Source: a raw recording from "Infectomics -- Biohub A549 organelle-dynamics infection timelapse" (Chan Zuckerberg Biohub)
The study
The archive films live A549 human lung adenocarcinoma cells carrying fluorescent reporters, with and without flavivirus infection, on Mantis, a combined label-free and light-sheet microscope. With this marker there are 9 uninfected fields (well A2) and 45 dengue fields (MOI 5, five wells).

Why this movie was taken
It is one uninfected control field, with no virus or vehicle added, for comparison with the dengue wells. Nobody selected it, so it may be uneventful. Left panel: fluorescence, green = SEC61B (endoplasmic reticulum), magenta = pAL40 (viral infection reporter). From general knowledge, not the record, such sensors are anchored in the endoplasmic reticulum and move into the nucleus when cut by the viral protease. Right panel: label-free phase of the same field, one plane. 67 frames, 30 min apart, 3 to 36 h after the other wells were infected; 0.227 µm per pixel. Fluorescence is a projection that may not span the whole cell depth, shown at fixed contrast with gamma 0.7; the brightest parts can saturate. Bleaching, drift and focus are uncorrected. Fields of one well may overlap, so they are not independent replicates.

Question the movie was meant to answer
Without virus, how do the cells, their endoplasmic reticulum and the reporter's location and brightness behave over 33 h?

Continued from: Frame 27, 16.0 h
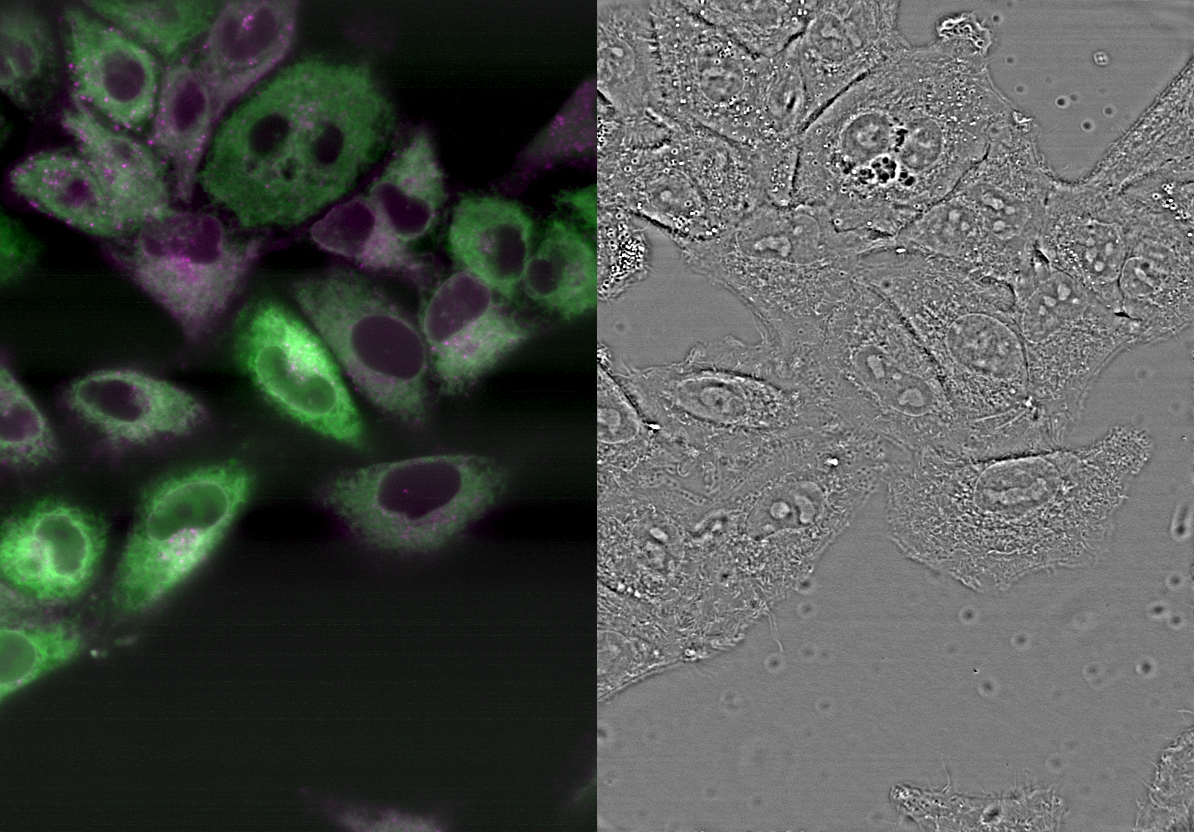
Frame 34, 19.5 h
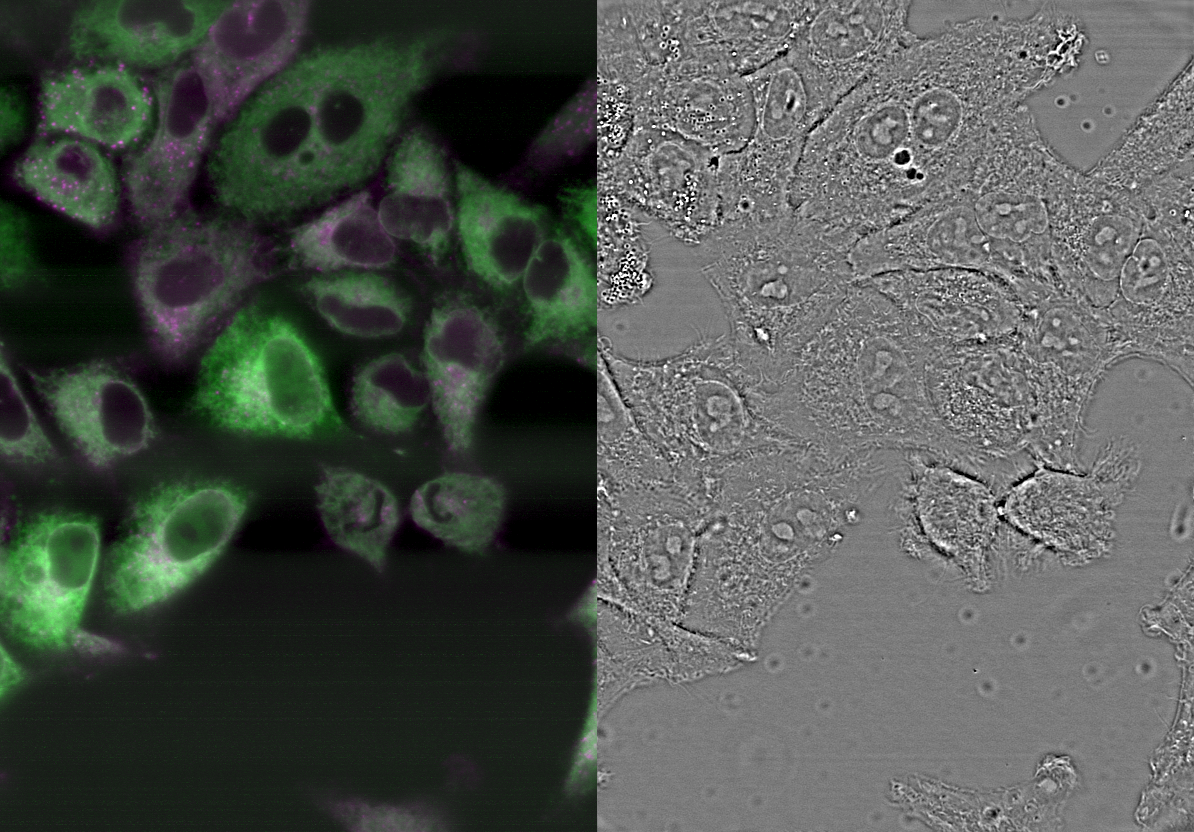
Two more A549 cells divide, so proliferation continues without virus. The cell right of the central bright cell still has a smooth oval nucleus at 17.5 h; by 18.0 h it is round, with a straight SEC61B-poor band, most likely the metaphase plate, and has two daughters by 18.5 h. The flat lower-right cell has a smooth oval nucleus at 18.5 h, a fragmented SEC61B-poor area in a contracted body at 19.0 h, and two daughters by 19.5 h. ER surrounds their curved, probably still compact chromatin. Neither mother showed deep clefting in these frames, further weakening it as a mitotic sign.

The binucleate cell's vacuole cluster consolidates into one dominant body by 18.0 h, with a smaller one beside it by 19.5 h. Repeated fusion and fission now fits better than one-way growth or emptying. Its two nuclei keep nearly the same spacing, about 13 to 14 µm centre to centre, as the cell elongates.

The central bright cell's indented nucleus becomes a smooth oval, showing that the deformation is reversible in interphase. A small SEC61B-lined compartment beside the lower-left nucleus may be the earlier micronucleus, out of view before. No nucleus shows a clear reporter increase.

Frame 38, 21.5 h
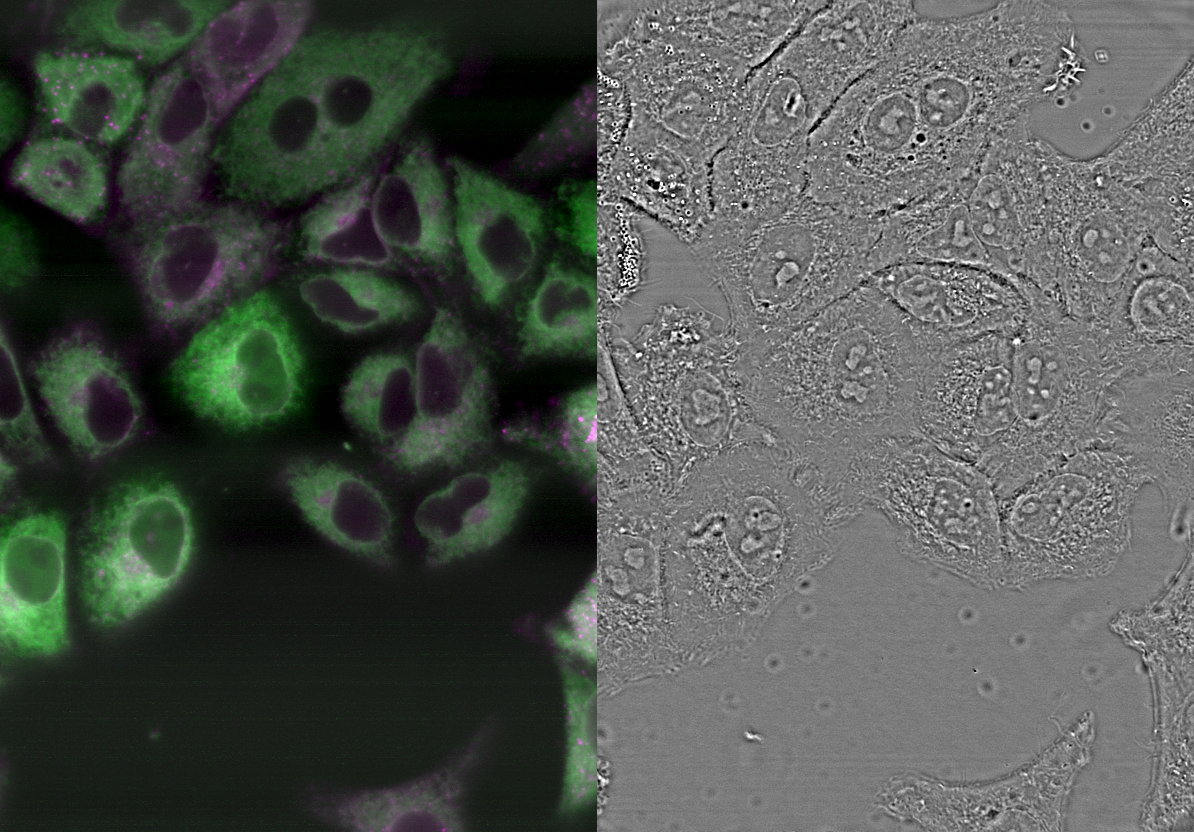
The newest daughters return quickly to interphase, and no further division is apparent. The lower-right pair is spread by 20.0 h with SEC61B-lined nuclei. One nucleus stays oval, while its sister's bends into two lobes around reporter-bearing perinuclear organelles by 21.5 h. The central bright cell's oval nucleus also regains a waist, and the narrow cell above it becomes dumbbell-nucleated, so nuclear deformation is recurrent and not tied to mitosis.

The binucleate cell's dominant body shrinks from 20.5 h, leaving small bodies, consistent with another fission or emptying cycle. At 20.0 h the lower-left compartment appears continuous with a nucleus curving around bright ER, favouring a lobe over the micronucleus suggested earlier, though this cell is drifting out of view.

In the cell above the central bright one, reporter puncta move from its lower tail to beside the nucleus, probably by microtubule transport. A cell spreading in from the right edge carries bright cytoplasmic reporter clusters: strong signal here can stay outside nuclei without virus.

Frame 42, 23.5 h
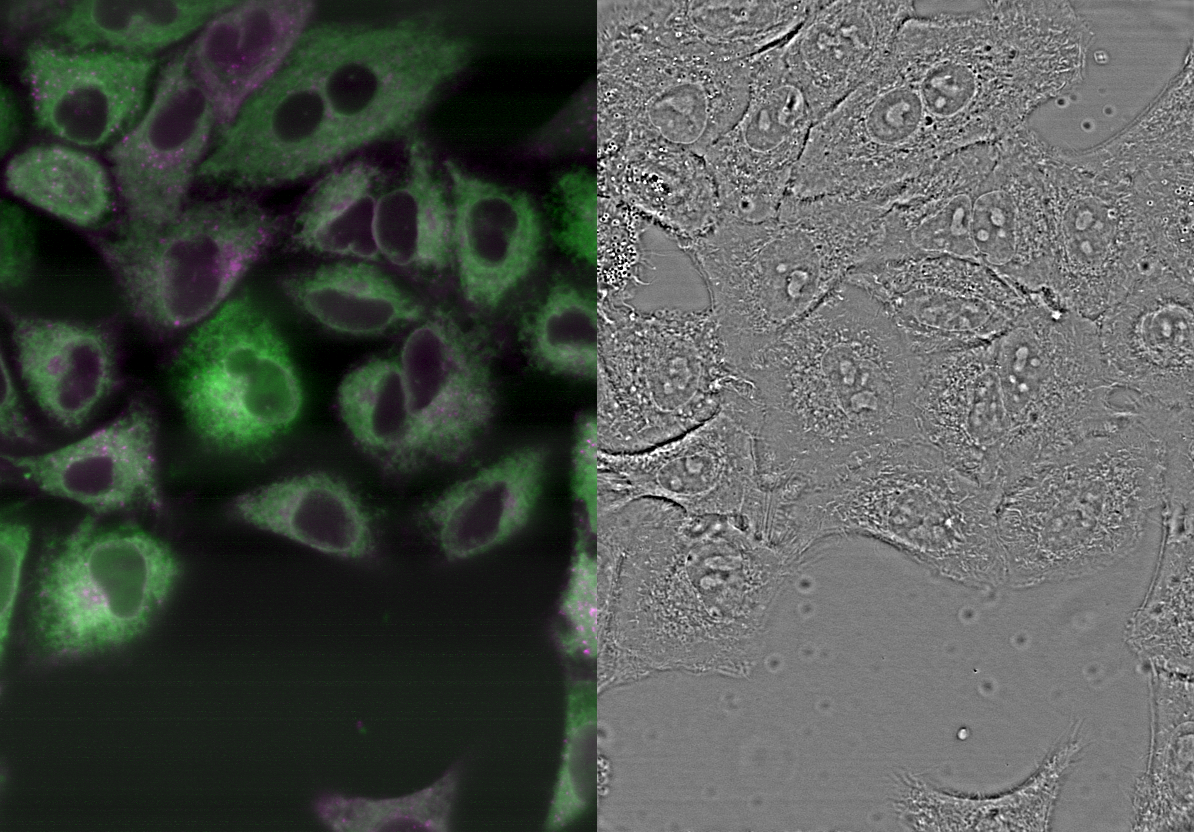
The A549 cells spend this interval rearranging rather than dividing. One SEC61B-positive cell migrates in from the left edge: its ER comes into view by 22.5 h, its nucleus by 23.0 h, and by 23.5 h the nucleus has advanced by roughly its own length. The cell wedges between two neighbours, probably by actin-driven protrusion and contraction, while the bright cell below shifts away. Its reporter puncta stay cytoplasmic. The right-edge cell with strong reporter clusters instead withdraws largely from view by 23.5 h.

Interphase nuclei keep changing shape in both directions. The central bright cell's nucleus becomes deeply two-lobed at 22.0 h, relaxes by 23.0 h and is cleft again by 23.5 h, while the dumbbell nucleus in the lower-right pair becomes oval. The cell left of the central bright one gains a notch holding a compact reporter patch, again consistent with perinuclear organelles sitting in, or pressing on, the envelope.

The binucleate cell's remaining bodies are no longer prominent, although a change of focus could contribute. No nuclear reporter rise is evident.

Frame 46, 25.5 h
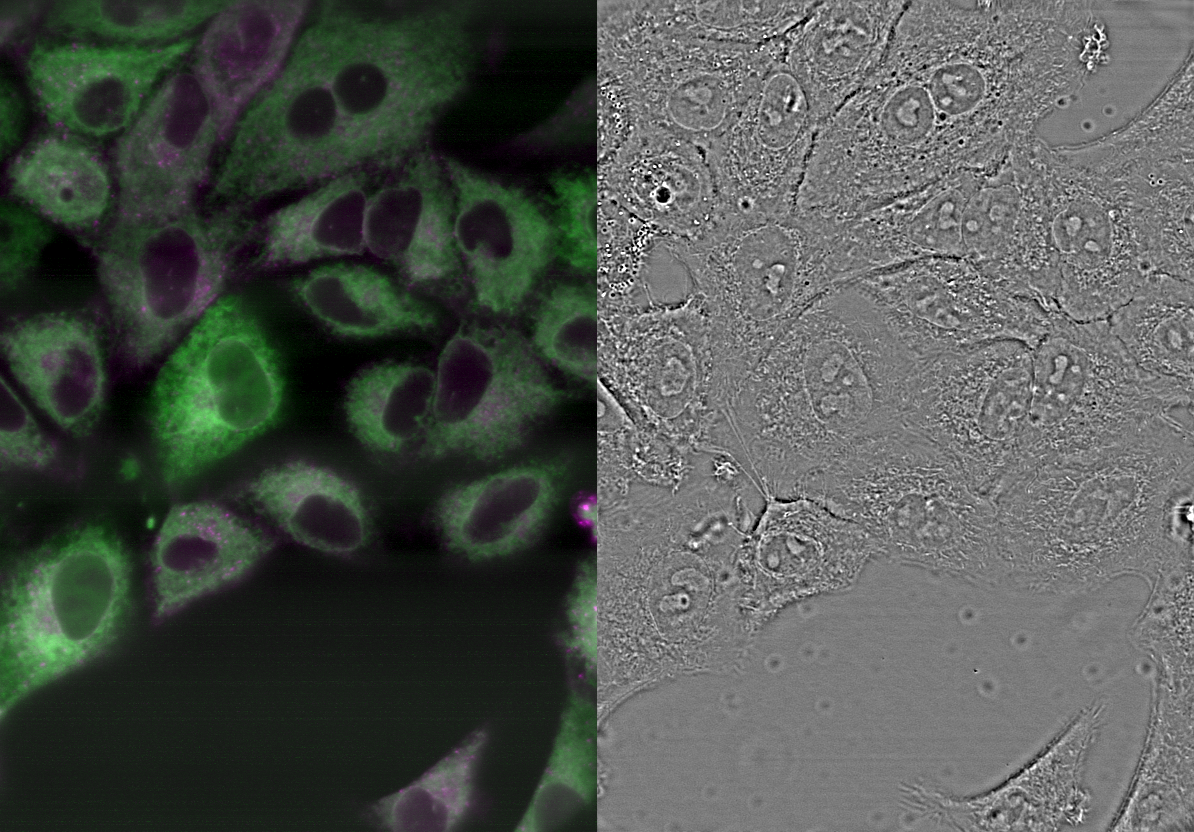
The migrating A549 cell breaks through the group to its free margin. From 24.0 h it turns between the two bright cells, nucleus toward the open substrate and puncta-rich tail behind. The tail thins by 25.0 h and is retracted by 25.5 h, leaving fibres across the gap, which fits cycles of protrusion, adhesion and actomyosin-driven rear contraction. Its puncta regroup beside the nucleus but stay cytoplasmic.

Both bright cells elongate while their nuclei smooth: the lower one's notch is gone by 24.5 h, and the central one's cleft becomes a shallow crease by 25.5 h. The lower-edge cell is flat at 23.5 h, drawn up on radiating retraction fibres at 24.0 h, and at 24.5 h reappears small, blebby and polarised around a compact nucleus with clustered puncta, then respreads by 25.5 h. That half-hour sequence matches the divisions seen elsewhere in this field, so it probably divided with the sister out of view, although contraction and migration remain possible.

In a compact upper-left cell, one rounded, SEC61B-excluding body stands out by 25.5 h, perhaps a vacuole formed by fusion or an engulfed particle. A compact, reporter-bright object at the right edge could be a rounded cell or dying fragment. No interphase nucleus clearly gains reporter.

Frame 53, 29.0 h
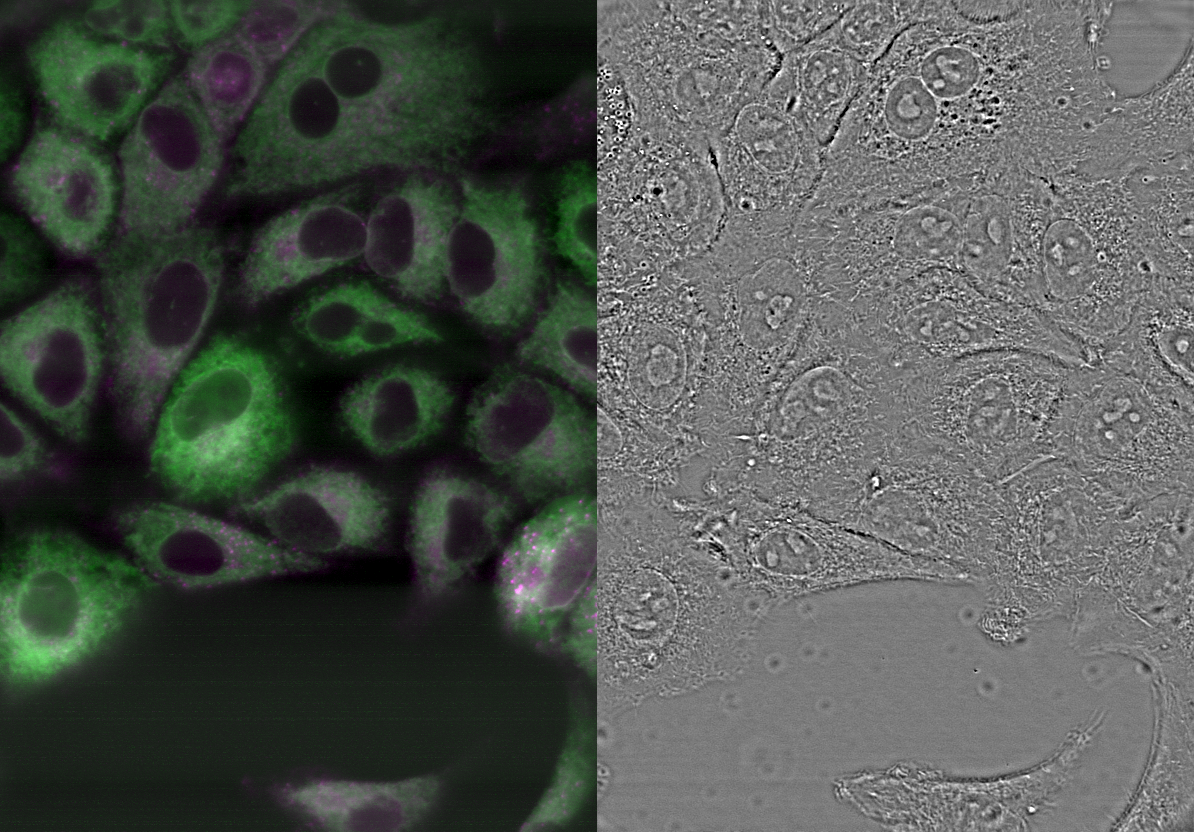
Two A549 divisions now keep the culture proliferating. The reporter-diffuse cell left of the binucleate one rounds at 26.5 h and has two daughters by 27.0 h; another rounded pair at the top edge at 28.0 h has flattened by 29.0 h.

As the first pair respreads, the lower daughter's nucleus looks reporter-rich, but the signal comes from a tight group of puncta lying over its lower half, where SEC61B also overlies the nucleus. The puncta-free upper half stays at about 0.6 to 0.7 of the cytoplasmic reporter level, little above the mother's 0.5 to 0.6 before mitosis. The best reading is that perinuclear organelles, probably drawn to the centrosome as microtubules re-form, sit above or below the nucleus in a small, thick cell, and the projection merges them. Import of freed reporter would fill the nucleus evenly, which it does not. Organelle overlap, rather than cleavage, can therefore imitate part of the infection readout.

The reporter-bright object at the right edge was probably the front of a living cell, which pushes in from 26.0 h with mainly cytoplasmic puncta. Its neighbour's nucleus folds, becomes lobed and partly recovers, perhaps under crowding. The narrow central cell's nucleus constricts, relaxes and constricts again.

The binucleate cell regains many small phase-dark bodies, consistent with recurring vesicle or lipid-droplet turnover.

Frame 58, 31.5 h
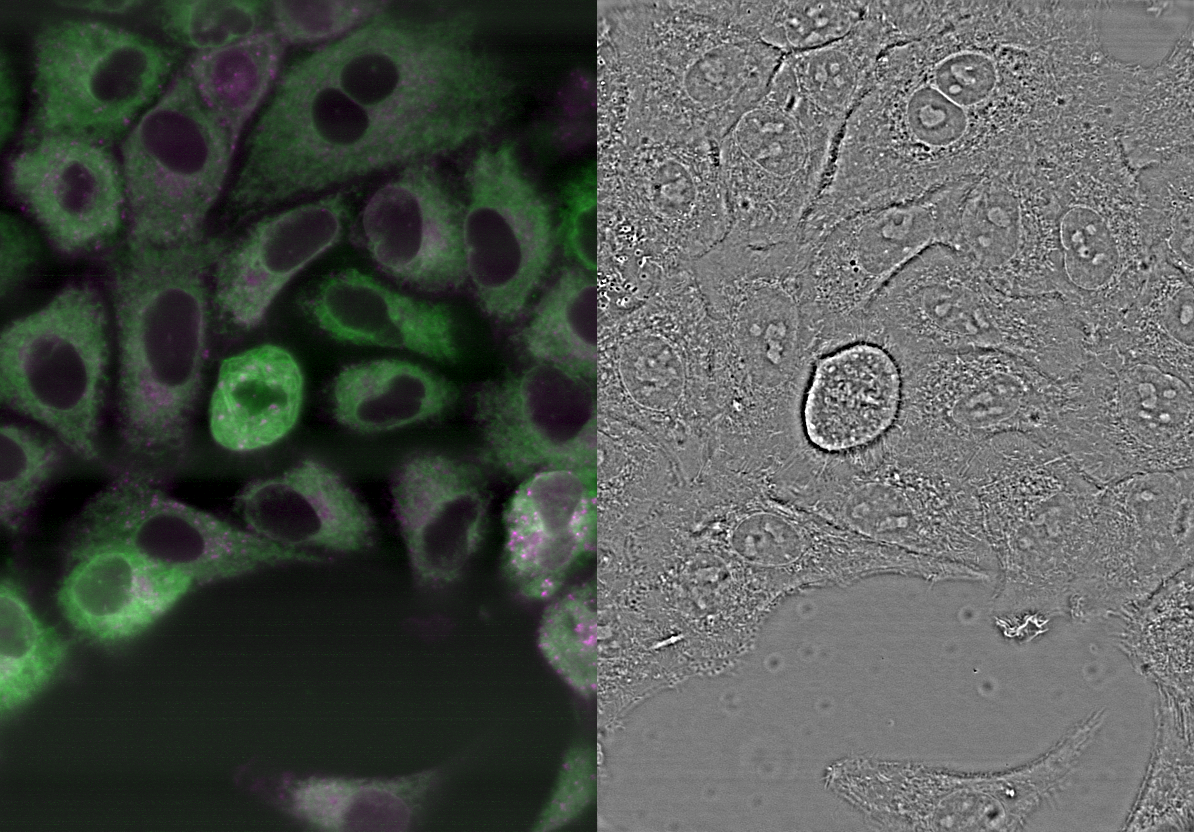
Two more A549 cells enter mitosis, and both are the strongly SEC61B-expressing cells. The lower-left one is flat at 29.5 h. At 30.0 h it is round and anchored by retraction fibres, its ER surrounding an elongated chromosome region, probably the metaphase plate. It has two daughters by 30.5 h, whose lobed nuclei become ovals by 31.0 h. The central bright cell narrows from 30.0 h, then rounds by 31.5 h, with layered peripheral ER and reporter puncta outside its SEC61B-poor centre. Both had smooth nuclei beforehand, again separating clefting from mitotic entry.

These two cells are sisters: followed frame by frame, both come from the bright cell that was cleaving at 6.5 h. The lower-left sister has therefore completed a whole cycle in about 24 h, and the central one is still in mitosis 25 h after its birth, so sisters born together divide at least an hour apart.

In the reporter-diffuse daughter, puncta still lie over the lower part of the nucleus, while the rest of that nucleus remains at about 0.5 to 0.6 of its cytoplasm; the apparent nuclear signal still reflects overlying organelles. The binucleate cell's phase-dark bodies become sparser by 31.5 h and its nuclei move closer, while the narrow central cell's nucleus loses its tight waist.

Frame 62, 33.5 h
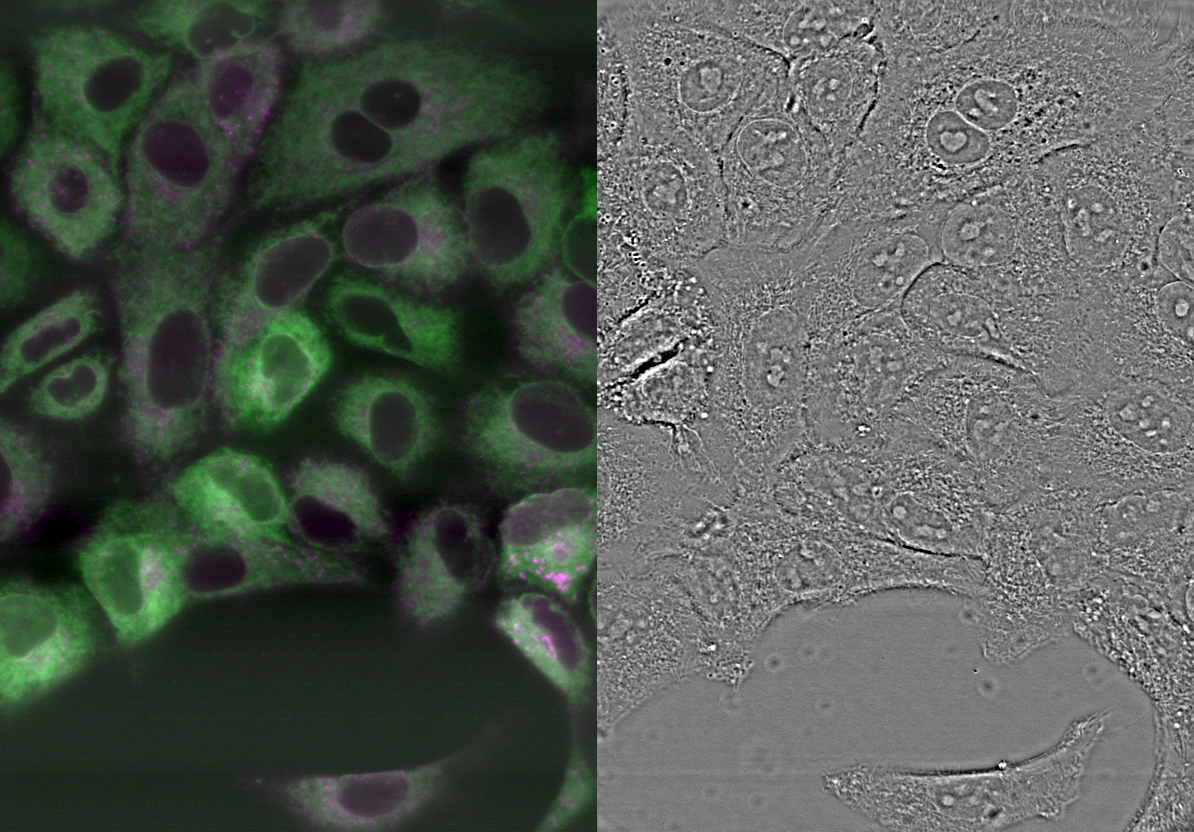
Division continues without virus, with two clear divisions and a third likely. The central bright A549 cell completes mitosis by 32.0 h, about 25.5 h after its own birth. Each daughter's nucleus first appears as separate SEC61B-lined compartments, still divided by ER or envelope at 32.5 h, then opens into one larger nucleus by 33.0–33.5 h. This probably reflects folds smoothing as chromatin decondenses and the envelope expands, and helps explain the lobed daughters seen earlier.

The left-edge cell, born by 11.0 h, loses its clear nuclear outline at 32.5 h while still angular, rounds by 33.0 h and has two daughters by 33.5 h, a cycle of about 22.5 h. Envelope breakdown apparently precedes full rounding. The lower right-edge cell is round at 32.0 h and has a nucleus again by 32.5 h; a second nucleus glimpsed beside it suggests division. Its reporter puncta line a nuclear cleft, which could be mistaken for nuclear reporter.

In the reporter-diffuse daughter, the puncta slide off the nucleus to one side by 33.0–33.5 h, leaving a plainly dark nucleus at about half the cytoplasmic level. That supports overlying organelles, rather than reporter inside the nucleus, as the source of its earlier brightness. The bright daughters show no nuclear reporter rise.

